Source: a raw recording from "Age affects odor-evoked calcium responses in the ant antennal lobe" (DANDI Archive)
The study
The authors use volumetric two-photon calcium imaging in living clonal raider ants (Ooceraea biroi) to ask whether odour coding in the antennal lobe differs between young, nurse-like ants (about two weeks old) and older, forager-like ants (about two months old). Ants received general odorants, alarm pheromones or paraffin oil solvent, with odours at 3% or 48%.

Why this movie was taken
It is one of many such trials, not chosen for what it shows: a 61-day-old female worker given 48% ethanol, a general odorant, triggered from 2.4 to 7.4 s. GCaMP6s is in Orco-positive olfactory sensory neurons and reports calcium in their axons in the glomeruli. Right antennal lobe; up is lateral, right is anterior. Top row: mean of 4 planes 25-70 µm deep; bottom row: 4 planes 85-130 µm deep. Left: fluorescence. Right: dF/F against the first 3 volumes (dark grey no change, brighter a rise, black a fall). 40 volumes, 1.21 s apart, 0 to 47.18 s; 0.385 µm per pixel. Only 8 of 33 planes are used, so some glomeruli are missed. Aligned in x and y only: depth shifts can cause flicker or mottling, and bleaching slow dimming. Contrast differs between rows.

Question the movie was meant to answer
Does calcium in the glomeruli change when this older ant is given ethanol, and if so where and when?

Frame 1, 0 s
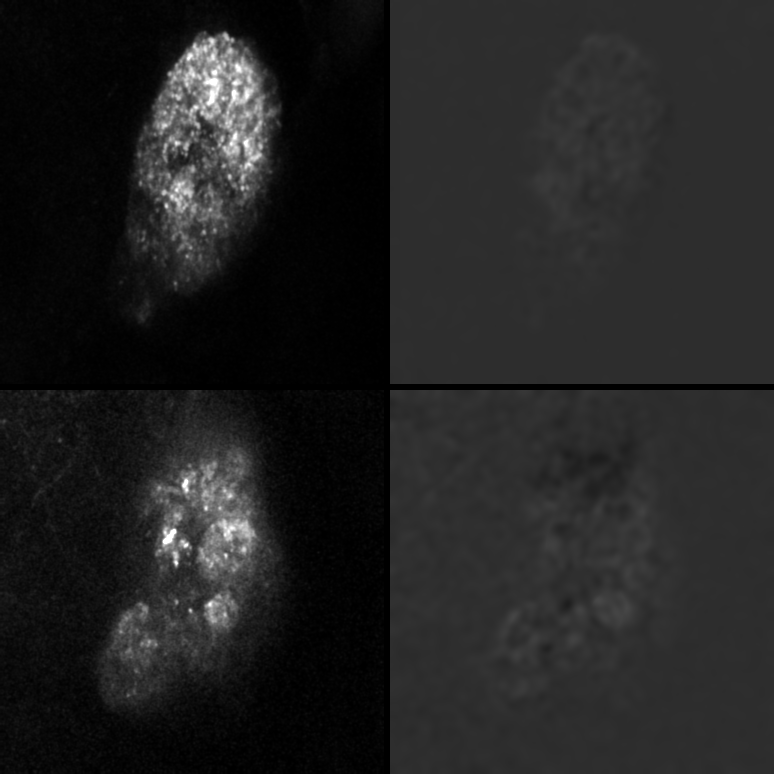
The antennal lobe is this worker's first olfactory relay, seen here before the odour arrives. Olfactory sensory neurons in the antenna carry odorant receptors paired with the co-receptor Orco. When an odorant opens these channels, the neurons fire, and calcium enters their axon terminals and drives transmitter release onto projection neurons and local interneurons. In insects generally, axons sharing a receptor tend to converge on one glomerulus, so an odour is represented by which glomeruli become active. Female ants have some 270 to 500 glomeruli, reflecting their expanded receptor family (PMC11160473).

Orco-positive axons fill the shallow lobe with a dense, granular neuropil in which single glomeruli are hard to separate. Deeper, their terminals form distinct rounded glomeruli, including a large posterior-medial one and a small compact one anterior to it. A thin neurite with a few bead-like swellings is also faintly visible outside the lobe, on its posterior-lateral side. This brightness reflects GCaMP6s content and axon density as well as resting calcium, so it is not itself evidence of activity.

The dF/F is nearly flat, partly because this volume belongs to its own baseline. The slight dip in the deep lateral lobe and faint rise in the small glomerulus precede the trigger, so they probably reflect depth shift or spontaneous fluctuation. The trial asks whether 48% ethanol recruits particular glomeruli in this older ant, broadly excites the lobe, or suppresses ongoing activity.

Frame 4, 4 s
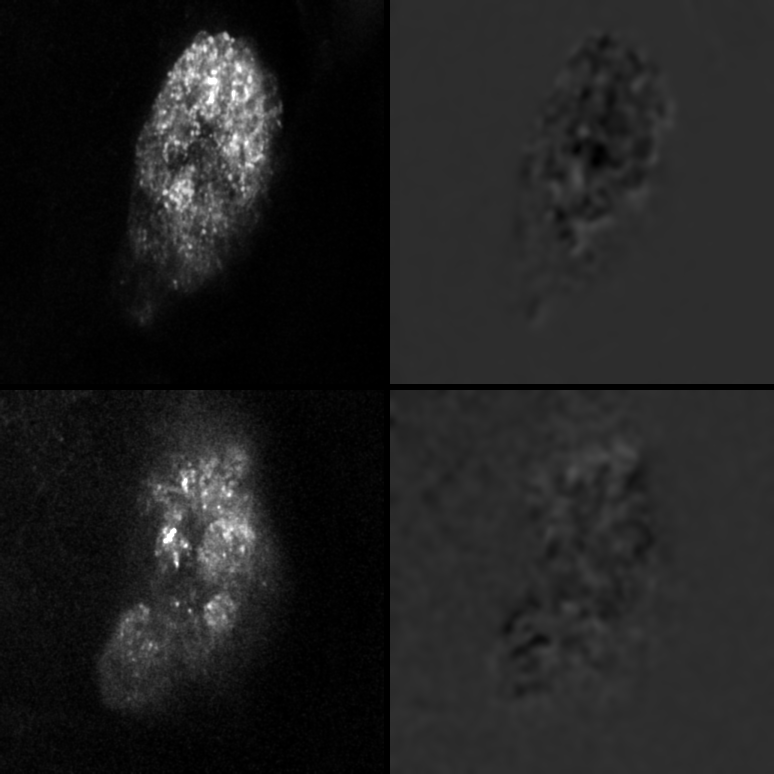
About a second after the trigger, no glomerulus shows a clear calcium rise, so ethanol has not visibly recruited a group of sensory axons in these planes. Odour must still travel to the antenna, enter the sensilla and open receptor channels, and GCaMP6s then takes a few hundred milliseconds to report calcium entry, so the response may simply not have developed yet.

The change so far is mostly a fall: the shallow neuropil darkens in dF/F, most strongly near its centre, and the large posterior-medial glomerulus acquires dark streaks. Ethanol could be reducing spontaneous firing, but loss of calcium across a glomerulus's terminals should dim it fairly evenly. These fine light-dark pairs, with a bright rim along the anterior edge of the shallow lobe, fit better with the brain shifting or deforming slightly, perhaps as the ant moves. The faint deep lateral rise was already present around trigger onset, too early to credit to odour.

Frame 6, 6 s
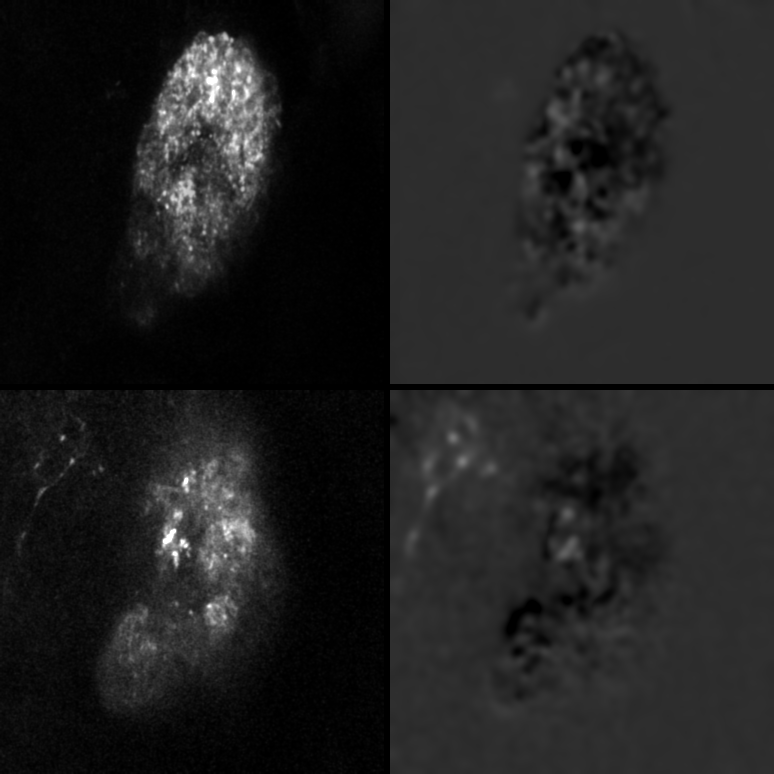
About 2.5 s after the trigger, a thin, beaded neurite outside the lobe, on its posterior-lateral side, shows this trial's first clear calcium rise. It was already faintly visible before the odour; at 5 s the same neurite and the same beads brighten about fivefold above their surroundings within one volume, and at 6 s they remain about fourfold brighter. A structure that stays in view and lights up along its whole length points to calcium entry rather than tissue sliding into the plane, although a small depth shift could add to it. Faint spots beside the shallow lobe rise too, so other branches probably take part. Its identity is unknown: it lies outside the glomeruli, and may be a sparsely labelled neuron driven by odour, by the air stream, or by movement or arousal.

Within the lobe, a small, already bright posterior-central cluster of terminals rises by only a few percent, a weak candidate at most, and a small patch on the posterior edge of the shallow neuropil begins to rise at 6 s. Elsewhere calcium signal falls: the deep lateral glomeruli reverse from slight rise to broad dimming. Inhibition could do this, but the neighbouring round glomerulus blurs and the large posterior-medial one darkens mainly along its lateral rim, favouring displaced tissue.

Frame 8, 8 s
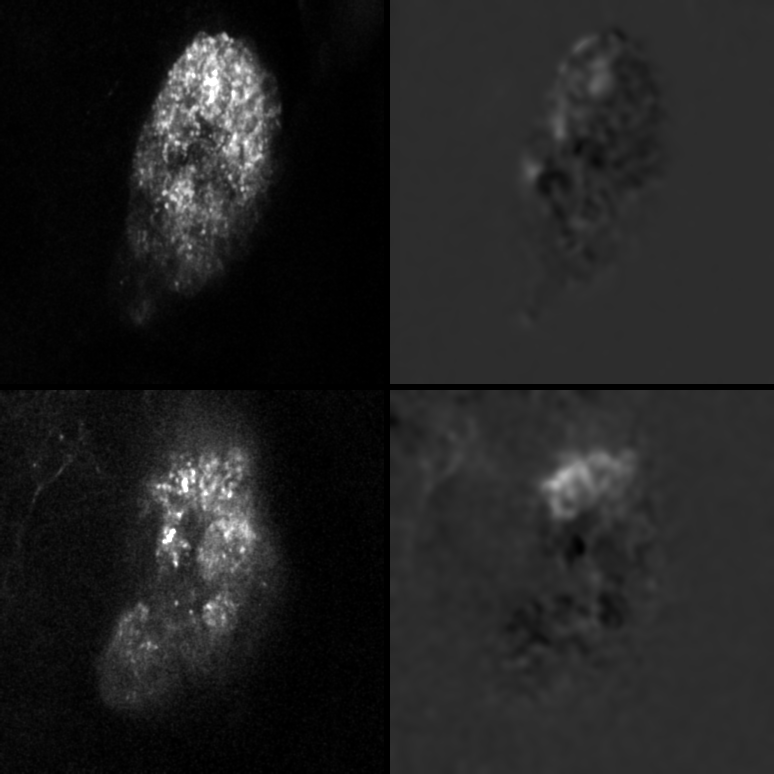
A group of sensory axons in the deep lateral lobe now rises above baseline, the first such group of glomeruli in this trial. The rise starts in the posterior part of this region at 7 s, about 5 s after the trigger, and by 8 s spans several adjoining glomeruli or lobules, averaging about 25% and reaching about 40% posteriorly, while most other deep glomeruli stay flat or dim. Ethanol may have activated a restricted set of receptor types. The same terminals dimmed and blurred at 6 s and now look sharper, so tissue motion probably contributes to the swing. If it is a response, its peak near the nominal odour offset suggests slow arrival at the antenna, gradual recruitment or an offset response.

In the shallow lobe, the small posterior-edge patch peaks at 7 s, about 25% above baseline, and eases by 8 s. It is a second, smaller candidate response, with a faster time course than the deep lateral group.

The beaded neurite fades gradually, still more than twice its pre-odour brightness at 8 s. Its decay over several seconds, with the same beads in place, fits calcium clearing after a burst. The posterior-central cluster's rise is lost, weakening it as an odour response.

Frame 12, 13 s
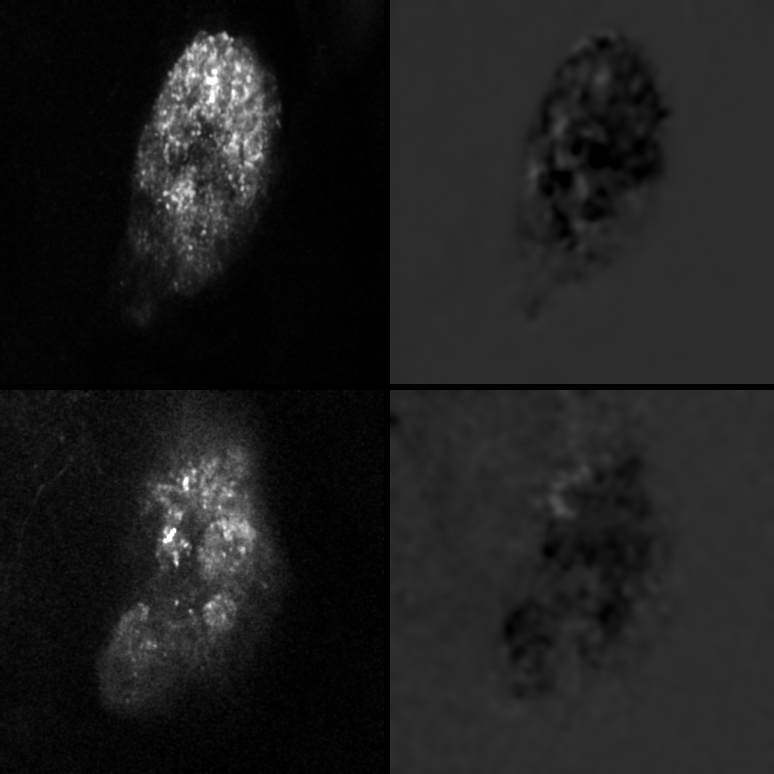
The axons in the deep lateral lobe stay mostly above baseline for several seconds after odour offset, then drop. Their rise shrinks sharply at 10 s, recovers at 11-12 s, and by 13 s only a posterior remnant stays at or just above baseline. Recovery in the same terminals argues against a true loss of firing at 10 s, so a brief depth shift probably explains the dip. If the rest is a response, lasting about 5 s past offset would suggest lingering odour or slow receptor deactivation, since GCaMP6s decay alone is probably too brief.

Outside the lobe, the beaded neurite declines steadily instead, without following the lateral dip and recovery: about twice its pre-odour brightness at 10 s, back to its pre-odour level by 13 s. Its calcium rise therefore lasts about 7-8 s. The shallow posterior-edge patch declines over the same seconds, from about 13% to 5%.

Calcium signal also falls below baseline across both shallow and deep neuropil, building from 11 s and deepest at 13 s. Reduced spontaneous firing or presynaptic inhibition by GABAergic local neurons is possible, but the lateral terminals blur again as they did at 6 s, which favours another depth shift and would exaggerate the drop in the lateral rise.

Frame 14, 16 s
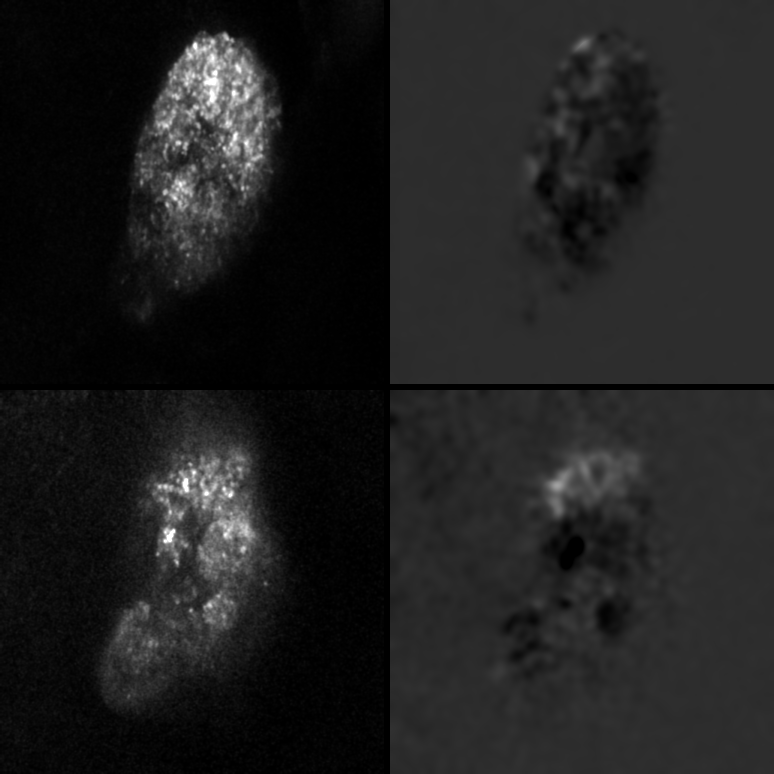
The sensory axons in the deep lateral lobe regain a raised signal about 8 s after nominal odour offset. The rise rebuilds from the posterior remnant at 15 s and by 16 s forms a continuous band reaching the anterior glomeruli, where terminals were below baseline at 13 s. Its pattern closely matches that at 8-12 s, so the drop at 13 s was probably in large part a depth-related dip. Lingering ethanol or sustained receptor activity could keep these axons firing, but a second, spontaneous or movement-related bout is possible.

The beaded neurite does not share this recovery: it sinks below its pre-odour brightness, so whatever drove it has ended, and depth drift or bleaching is probably dimming it further.

Depth change also weakens confidence in the lateral rise itself. Terminals along the anterior side of the posterior-central cluster drop out sharply, small ring-like profiles appear medial to it, and the compact glomerulus changes texture as it darkens. These look more like different tissue entering the planes than inhibition. The shallow neuropil partly recovers but stays patchily dim, so uniform suppression is less likely.

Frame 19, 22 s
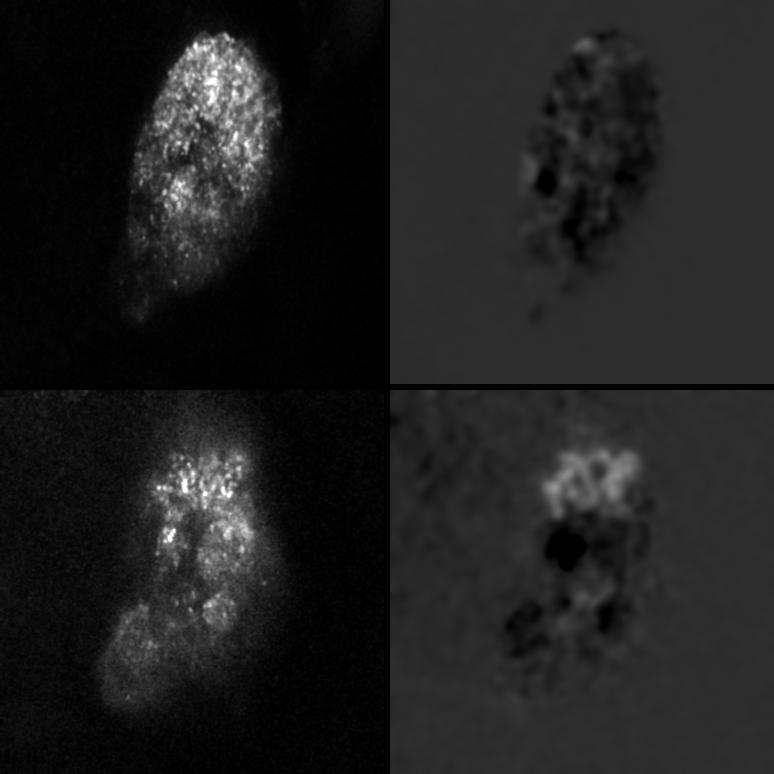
The deep lateral sensory axons lose and regain their calcium signal once more, now almost 15 s after nominal odour offset. Within one volume at 17 s their band falls from well above baseline to below it anteriorly, leaving only a posterior remnant. It stays low through 19 s, returns at 21 s, and by 22 s is stronger and more complete than at 16 s. GCaMP6s normally decays too slowly for such a drop, so tissue moving in depth probably contributes: the lateral terminals blur as they dim, while the neighbouring round glomerulus looks fuller, and this reverses by 22 s.

A spontaneous or movement-linked bout of firing could add to the later rise. Either way, the same glomeruli rise again without a new odour pulse and as strongly as at 8 s, so the earlier rise remains only a possible ethanol response. The shallow posterior-edge patch also flickers at 18-19 s, but far more weakly than at 7 s. The beaded neurite stays dark throughout.

The loss beside the posterior-central cluster instead persists and enlarges, suggesting lasting displacement, though local calcium loss remains possible. The shallow neuropil stays patchily dim.

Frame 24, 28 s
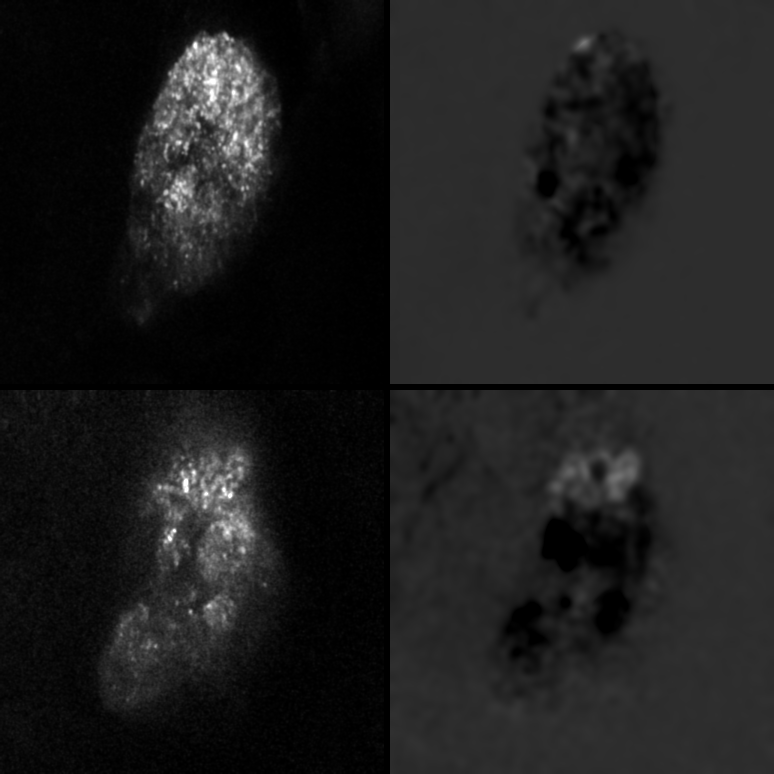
The deep lateral sensory axons keep a raised signal some 20 s after odour offset, while most other deep glomeruli fall further below baseline. The lateral rise drops sharply at 23 s, rebuilds through 27 s and eases slightly by 28 s, never regaining its strength at 22 s. It returns in nearly the 22 s pattern, around the same small unlit gap, but now stronger anteriorly than posteriorly, the reverse of 8 s. A lasting change in which terminals lie in the planes now seems likelier than repeated bouts of ethanol-driven firing. Sustained activity is still possible.

The fall is slower and steadier. The round glomerulus, the compact one and the lateral part of the large posterior-medial one darken progressively to 28 s. The compact glomerulus keeps its outline as it dims, so falling resting calcium could contribute, but presynaptic inhibition from a 5 s pulse would be unlikely to deepen this late. Slow drift in depth, with some bleaching, is more probable; bleaching alone would not spare the lateral axons. The shallow neuropil also stays dim.

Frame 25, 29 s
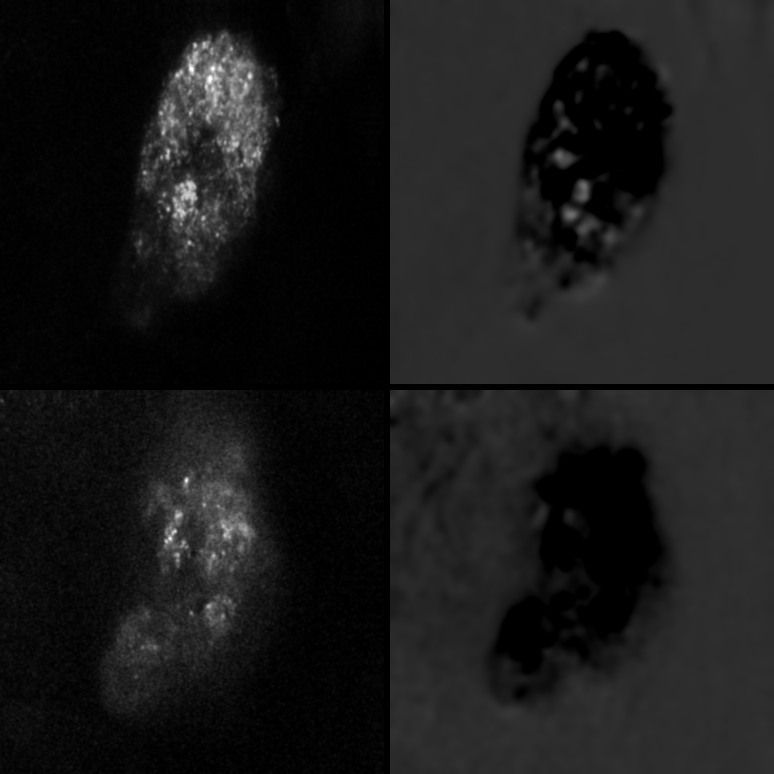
The whole antennal lobe appears to shift or deform abruptly, so its sensory axons are no longer sampled as before. Within one volume the deep lateral glomeruli go from above baseline to far below it, and almost all the deep and shallow neuropil darkens with them. A simultaneous collapse of calcium in so many receptor types would need lobe-wide silencing some 22 s after odour offset, and GCaMP6s would probably report it more gradually.

The anatomy changes too. The lateral terminals nearly vanish, and the round glomerulus changes texture. In the shallow lobe a dark round core opens, and the posterior-central cluster becomes more compact and distinct, with scattered rises around it. Different tissue has probably entered the planes, perhaps because the ant's muscles or gut moved the brain. Some true calcium loss cannot be excluded, but neither the fall nor these small rises can be credited to ethanol. The lateral rise's sudden loss further supports its dependence on depth.

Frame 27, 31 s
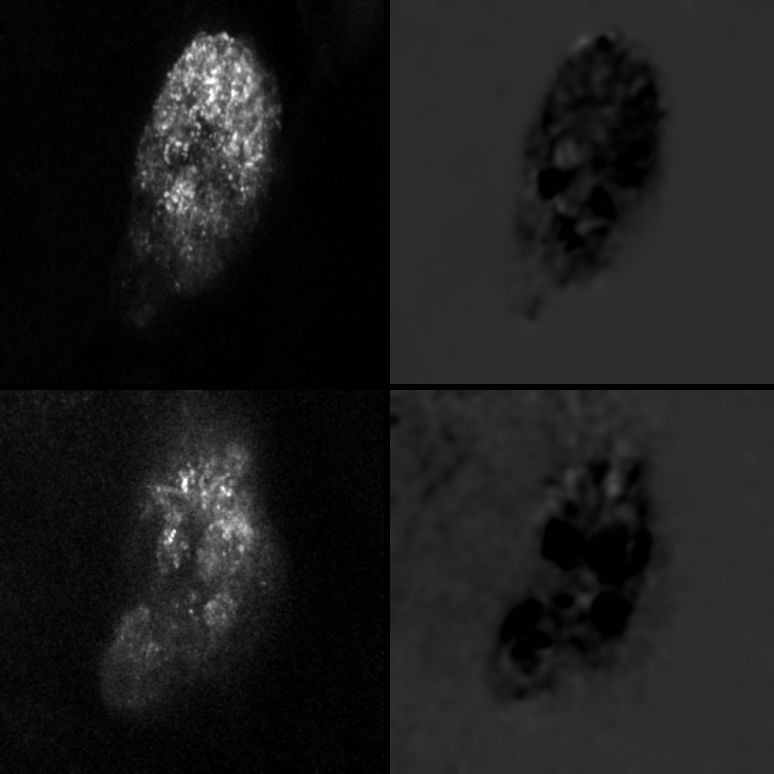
The antennal lobe largely relaxes back from its abrupt displacement, bringing many of the same sensory axons into the sampled planes again. The shallow neuropil recovers first, mostly by 30 s, and its dark central core partly fills with terminals. The deep lateral terminals are still far below baseline then, but by 31 s their granular endings are clearly visible again and a few small spots rise slightly above it. Renewed firing could brighten terminals this quickly, but here structure returns along with signal, which supports the displacement reading over lobe-wide silencing at 29 s.

Recovery is selective: the round and compact glomeruli, the deep terminals posterior to the round one, and the lateral part of the large posterior-medial glomerulus stay well below baseline. Most of these were already dimming by 28 s, so a brief movement was probably superimposed on slower drift and bleaching, although some lasting local calcium loss is possible. The weak, patchy lateral rise is no evidence of renewed ethanol response.

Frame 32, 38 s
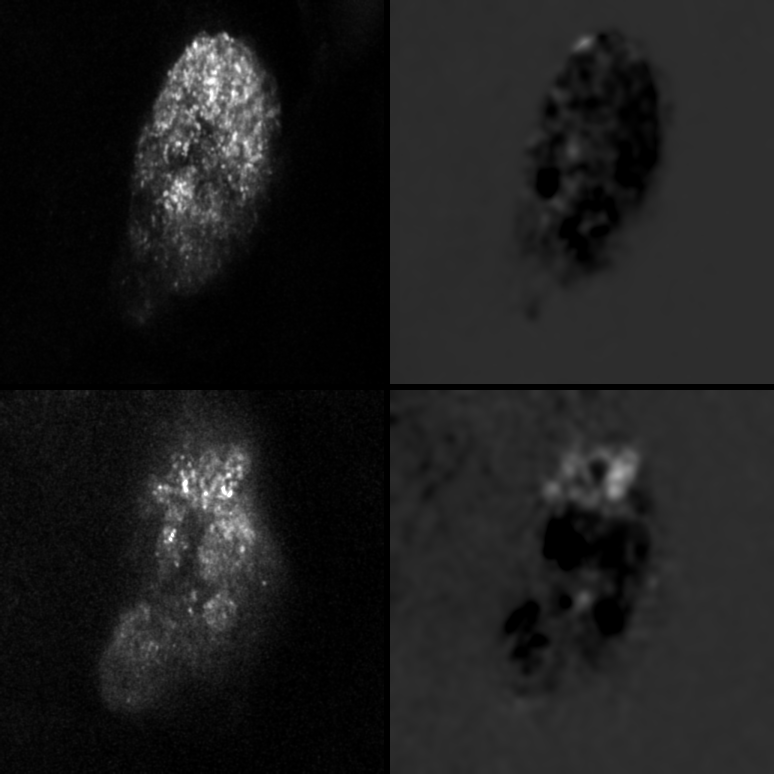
The deep lateral sensory axons regain a strong signal about 30 s after odour offset, after the lobe is apparently displaced once more. At 33 s the lateral glomeruli fall back below baseline along with most other deep glomeruli, so the 31 s relaxation was not a steady settling. The lateral terminals partly return at 34 s, waver, then jump at 38 s into a broad band around the same small unlit gap. Their granular endings also become crisper and more numerous, so these axons have probably moved back into the sampled planes. A spontaneous or movement-linked burst could add to the final jump, but delayed ethanol firing is unlikely.

The round and compact glomeruli stay well below baseline, while the large posterior-medial one partly recovers. That recovery weakens bleaching or lasting inhibition as its main cause of dimming. The shallow neuropil stays patchily dim, with only a small rise at its posterior-lateral edge.

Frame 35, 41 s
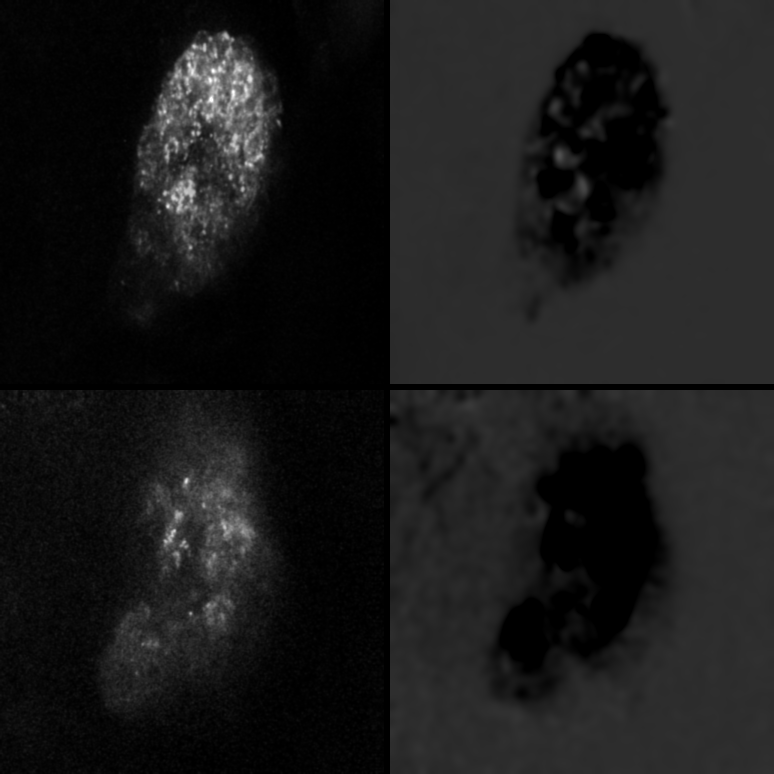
The antennal lobe appears to be displaced abruptly a second time, about 12 s after the 29 s event, and its sensory axons again slip out of the sampled planes. Until 40 s the deep lateral axons hold a raised signal anteriorly, easing at 39 s and recovering at 40 s around the same unlit gap. Within the next volume that signal falls far below baseline, together with nearly all the deep glomeruli and most shallow neuropil.

The deep anatomy repeats closely: most lateral terminals vanish and the round glomerulus takes on the same texture as at 29 s. The shallow lobe follows only part of the way, with its dark core reopening slightly and fewer small rises around the posterior-central cluster. A return toward the same configuration suggests a recurring body movement, perhaps muscle or gut contraction, displacing mainly the deeper lobe this time. Synchronous silencing could darken many glomeruli, but would not readily reproduce an altered structure, and GCaMP6s would probably decay more slowly. Some real calcium loss may be hidden beneath the motion; nothing here, over 30 s after odour offset, can be credited to ethanol.

